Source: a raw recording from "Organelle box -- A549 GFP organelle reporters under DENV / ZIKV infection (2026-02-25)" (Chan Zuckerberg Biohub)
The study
Live A549 human lung adenocarcinoma cells, each well carrying one GFP-tagged organelle marker, were imaged in 3D every 6 hours on a spinning-disk confocal: two uninfected wells, one Dengue-infected and one Zika-infected well per marker. The collection allows organelle reporters to be compared with and without infection.

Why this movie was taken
It is one field of uninfected control well A1, one of 18 control fields for this marker; nobody chose it for what it shows. Left panel: GFP-tagged EDC4, a P-body marker, as the archive's maximum projection, which may not span the cells' whole depth; it is reduced in size and shown with gamma 0.7 and fixed contrast, so the brightest parts can saturate. Right panel: label-free phase of the same field, one plane, reconstructed from brightfield. Scale 0.352 µm per pixel. There are only 4 frames, at 0, 6, 12 and 18 h after the first; cells can move, divide or detach unseen between them. No correction for bleaching, drift or focus was added. Fields of one well may overlap and are not independent replicates.

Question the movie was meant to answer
Without virus, how do the EDC4 signal (its level, distribution and any puncta) and the cells' number, shape and arrangement compare across 18 h, as a baseline for the infected wells?

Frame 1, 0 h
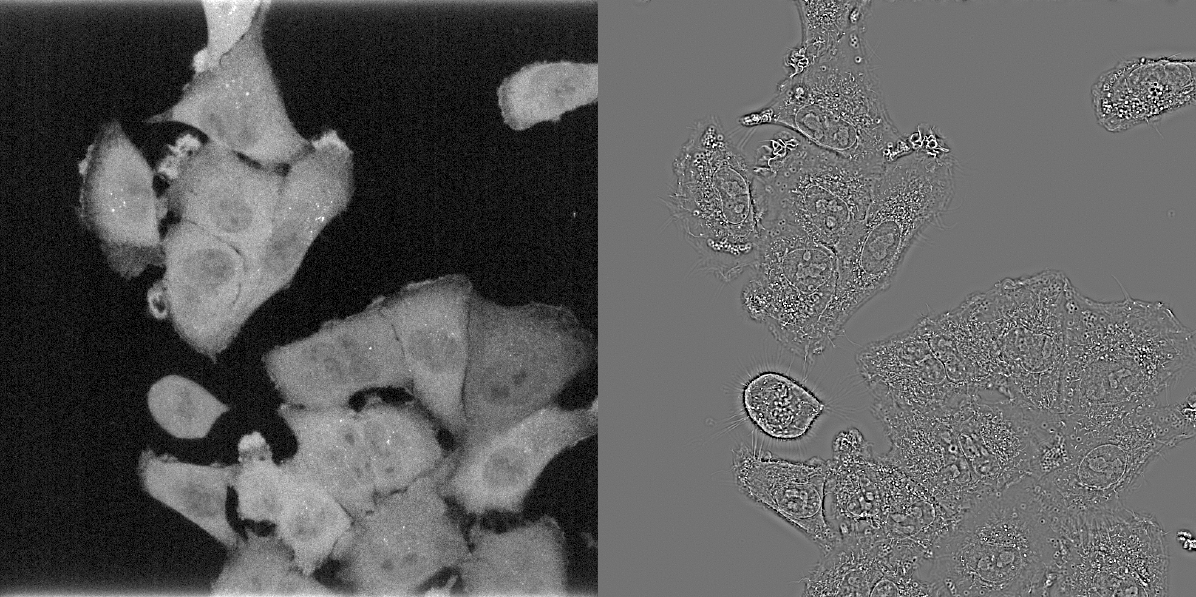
EDC4 is a large scaffold that gathers the decapping enzyme DCP2 with DCP1 and other decay factors, so that the 5′ cap can be removed from mRNAs headed for decay. In other cells, part of the EDC4 pool condenses with these partners and translationally repressed mRNA into P-bodies, which change with translation, stress and cell cycle. Dengue and other flaviviruses have been reported to interfere with P-body assembly, and Zika to sequester P-body components (PMC10747610), so these uninfected cells show how far the marker and the culture vary without virus.

At the start, most EDC4-GFP is spread through the cytoplasm. It is modestly weaker over nuclei, by roughly 10–20%, and weakest in spots matching the nucleoli seen in phase. Only some cells hold obvious puncta, notably several in the upper island; these are probably P-bodies, though the marker alone cannot exclude other aggregates or autofluorescent granules. Overall level also differs between neighbours, through expression or cell thickness.

The A549 cells are subconfluent, covering about 45% of the field in flat epithelial islands with free edges. Some margins carry bright, blebbed protrusions. One isolated cell is compact, with a strong phase rim and fine fibres radiating to the substrate. It shows no clear nuclear outline or nucleoli, and a faint central band where EDC4 is about 13% weaker, so it is plausibly in mitosis; without a DNA marker the band is too weak to settle this.

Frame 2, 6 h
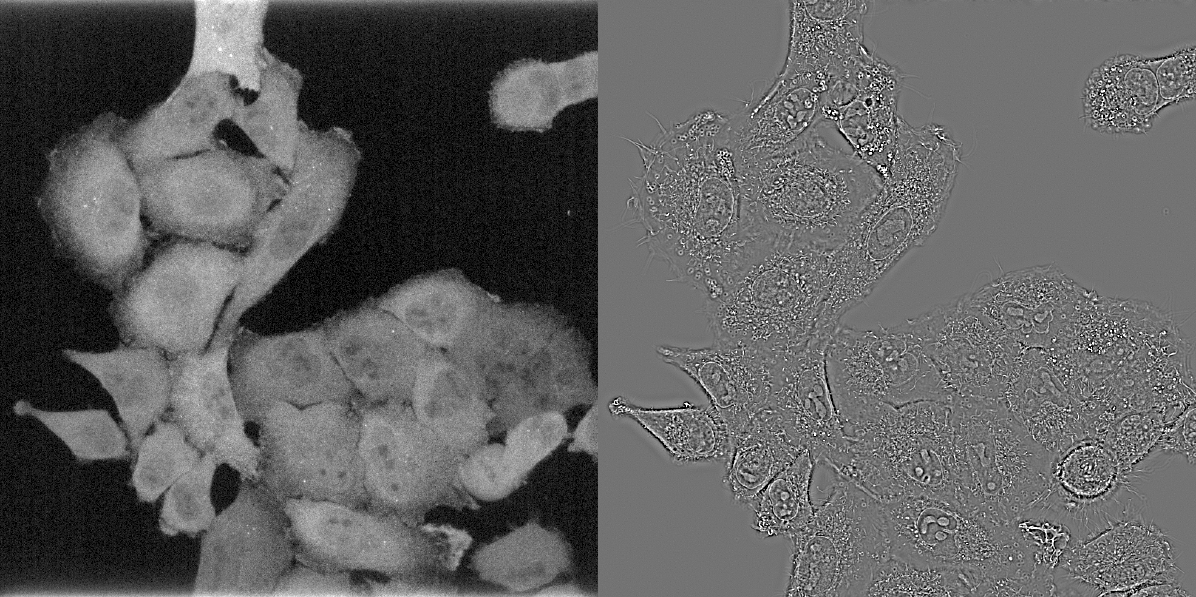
The uninfected culture is spreading, moving and probably proliferating: cells now cover about 55% of the field, up from 45%, and the two islands touch. Upper-island cells have flattened, with EDC4-GFP fading into broad, probably thin margins, while most of their blebbed protrusions have gone.

The isolated compact cell is gone, and its neighbourhood now holds two adjacent pairs of small cells, one angular and one compact, where there had been only it and a wedge-shaped neighbour. At least one pair is plausibly its daughters, which supports the mitotic reading. The large triangular cell in the upper island likewise gives way to two smaller cells, but six unseen hours leave migration possible. A different cell has rounded beside the lower island, with retraction fibres, a strong phase rim and a narrow central band where EDC4 is about 16% weaker, matched by short bars in phase. This is probably another metaphase plate.

EDC4 remains mostly cytoplasmic, its typical level within cells about 10% lower, as flattening or slight bleaching could produce. The left upper cell keeps its cluster of puncta. Its elongated neighbour on the right has lost the tight bright group beside its nucleus but still shows about six spots, most of them dimmer. Without virus, probable P-bodies therefore already vary cell by cell, perhaps through exchange with the diffuse pool, though flattening or focus could contribute.

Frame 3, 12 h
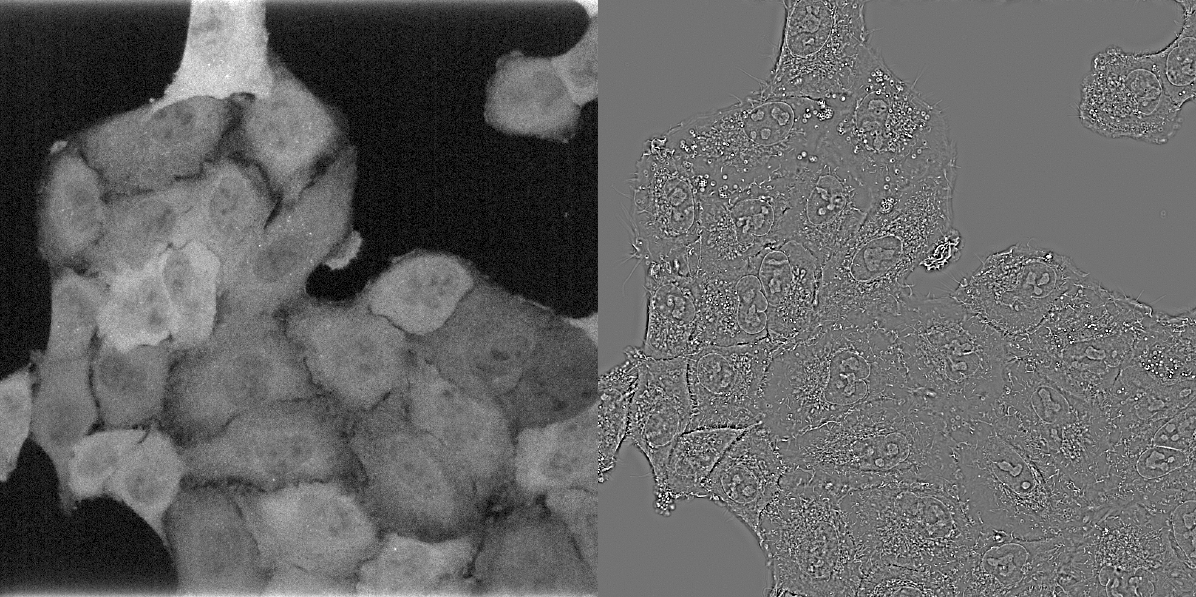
The uninfected culture is closing into a more continuous epithelial sheet through spreading, movement and probably division, with cells now covering about two-thirds of the field. They fill most of the gap between the former islands, leaving only a notch beside the elongated puncta-bearing cell. Two large upper-island cells have apparently each been replaced by two smaller neighbours. The lower pair has similarly strong EDC4-GFP and a shared border, as expected of sisters, although no mitosis was captured there. The rounded, probably metaphase cell beside the lower island is gone. Close to its former place, two nuclei with reformed nucleoli lie face to face in similarly bright cytoplasm, so these are plausibly its daughters, though a neighbour could be the source.

EDC4 stays mainly cytoplasmic and weaker over nuclei. Compact cells are brighter than flattened neighbours, so thickness could explain much of that difference; the typical level within cells is about 20% below the start. The left upper cell, or its successor, has lost its brightest puncta and covers about half its former area. It may be a daughter: P-bodies dissolve in mitosis and daughters start with fewer (PMC3534667). The elongated cell, which kept its area, holds about seven spots, essentially as at 6 h. The loss is therefore not shared by all cells, although sampling depth could also hide or reveal puncta.

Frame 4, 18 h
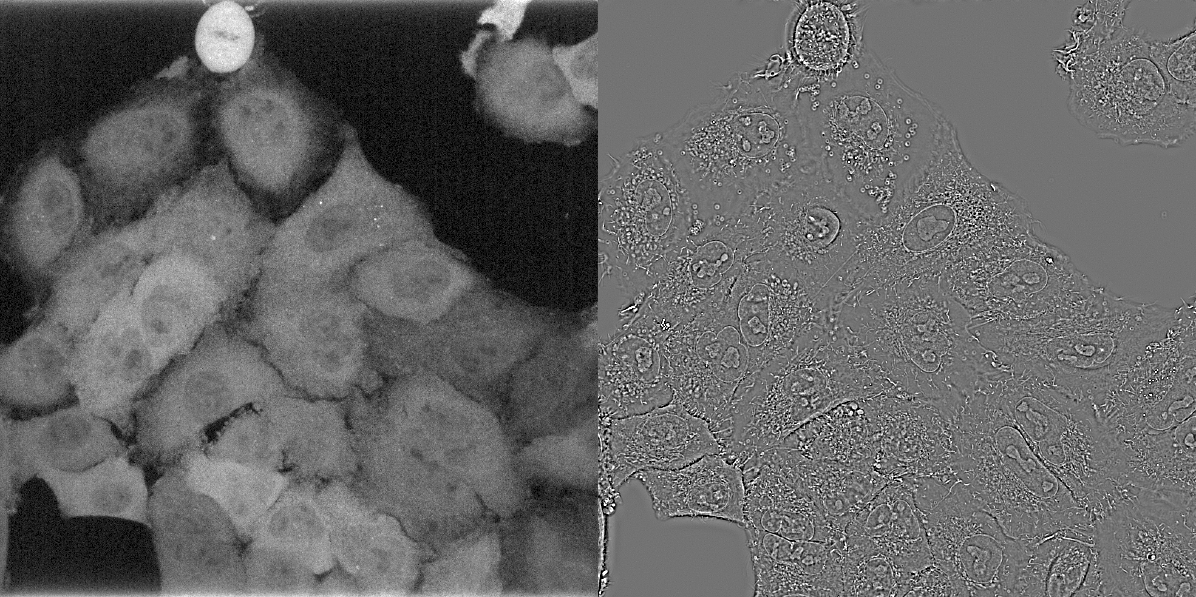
The uninfected culture keeps dividing and spreading, though coverage rises only slightly, to about 73%. A bright cell at the upper tip of the sheet, flat at 12 h, has rounded up with fine fibres at its edge, and a narrow central bar has about a quarter less EDC4-GFP than either side. This is very probably a metaphase plate seen edge-on. The cell was already about twice as bright as typical cells when flat, and rounding goes with only about 15–20% more signal, so higher expression probably explains most of its brightness. P-bodies labelled for EDC4 are undetectable in mitosis in other human cells (PMC3534667). This cell fits that: it held a few spots in its visible part earlier, and none rises above noise now, although almost none of its signal is saturated.

Below it, two cells have spread thin margins, leaving EDC4 strongest around their nuclei. The puncta-bearing cell and its neighbours have closed the notch into a smooth free edge, while the lower-left gap remains. The bright pair is still adjacent and somewhat dimmer, as further flattening could produce.

The puncta-bearing cell keeps about as many spots as at 12 h, but several are now brighter, mostly on one side of its nucleus. Fusion, growth or sampling depth could explain this. Over 18 h, the baseline is mostly diffuse EDC4 with sparse, cell-specific puncta.

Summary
EDC4 gathers the decapping factors DCP2 and DCP1 in the 5′-to-3′ mRNA decay pathway. In other cells it is also a core P-body component. Here most EDC4-GFP stays diffuse in the cytoplasm and weaker over nuclei, while a few cells hold puncta, probably P-bodies.

At 0 h the A549 cells form separate epithelial islands, some with blebbed margins, and one isolated compact cell is plausibly mitotic. By 6 h the islands touch, upper-island cells have flattened, and the compact cell has given way to small paired cells, plausibly including its daughters. Another cell has rounded with a probable metaphase plate. By 12 h the cells form a nearly continuous sheet, two large upper cells appear replaced by pairs, and two apposed nuclei lie near the lost rounded cell. At 18 h cells have closed the notch and thinned at some margins. A rounded cell at the sheet's tip is very probably in metaphase; it was already bright when flat at 0, 6 and 12 h, so higher expression probably explains most of its brightness. Spreading, movement and division together account for the fuller field.

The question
This movie answers partly. The typical EDC4-GFP level within cells falls gradually, to about 25% below the start by 18 h, while cell cover rises from about 45% to 73%. Two of three other uninfected fields fall by about 20% and one does not; flattening, bleaching and changing cell mix cannot be separated here. Puncta remain sparse and cell-specific: the left upper cell's cluster, clear at 0 and 6 h, has faded by 12 h, while the elongated cell keeps roughly six to eight spots at all four times, with varying brightness. Few spots elsewhere rise above noise, so no field-wide puncta trend can be claimed. The cells go from roughly 23 to 33 nuclei in view, and from islands at 0 h to a sheet at 12–18 h; migration contributes an unknown share. Infected wells must therefore be compared at matched time and density. One field with limited depth cannot give puncta rates, and viral effects are not tested here.

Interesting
1. The probable metaphase cell at 18 h shows diffuse EDC4 without detectable puncta, although a few spots were visible in it at 0, 6 and 12 h and almost none of its signal is saturated. This fits mitotic P-body dissolution, seen by live imaging in other human cells (PMC3534667). I have moderate confidence, because it is one cell with few spots, partly outside the field when flat. Imaging every few minutes, with a DNA dye and DCP1A staining, would test it.

2. Two adjacent cells share unusually strong EDC4-GFP at 12 h and stay paired, though dimmer, at 18 h. Sisters may inherit similar expression or reporter protein. I am moderately confident they are sisters, less so about inheritance. Lineage tracking with volume-corrected intensity, or a second cytosolic marker, would separate expression from thickness.

3. Some cells in the upper island hold conspicuous phase-visible granules in all four frames, most clearly around nuclei near the sheet's upper edge at 12 and 18 h, without matching bright EDC4 puncta. They could be lipid droplets, lysosomes or lamellar bodies, since A549 cells have alveolar type II features. The granules are clear, but their identity is a guess. BODIPY, LysoTracker and ABCA3 labelling would distinguish these.

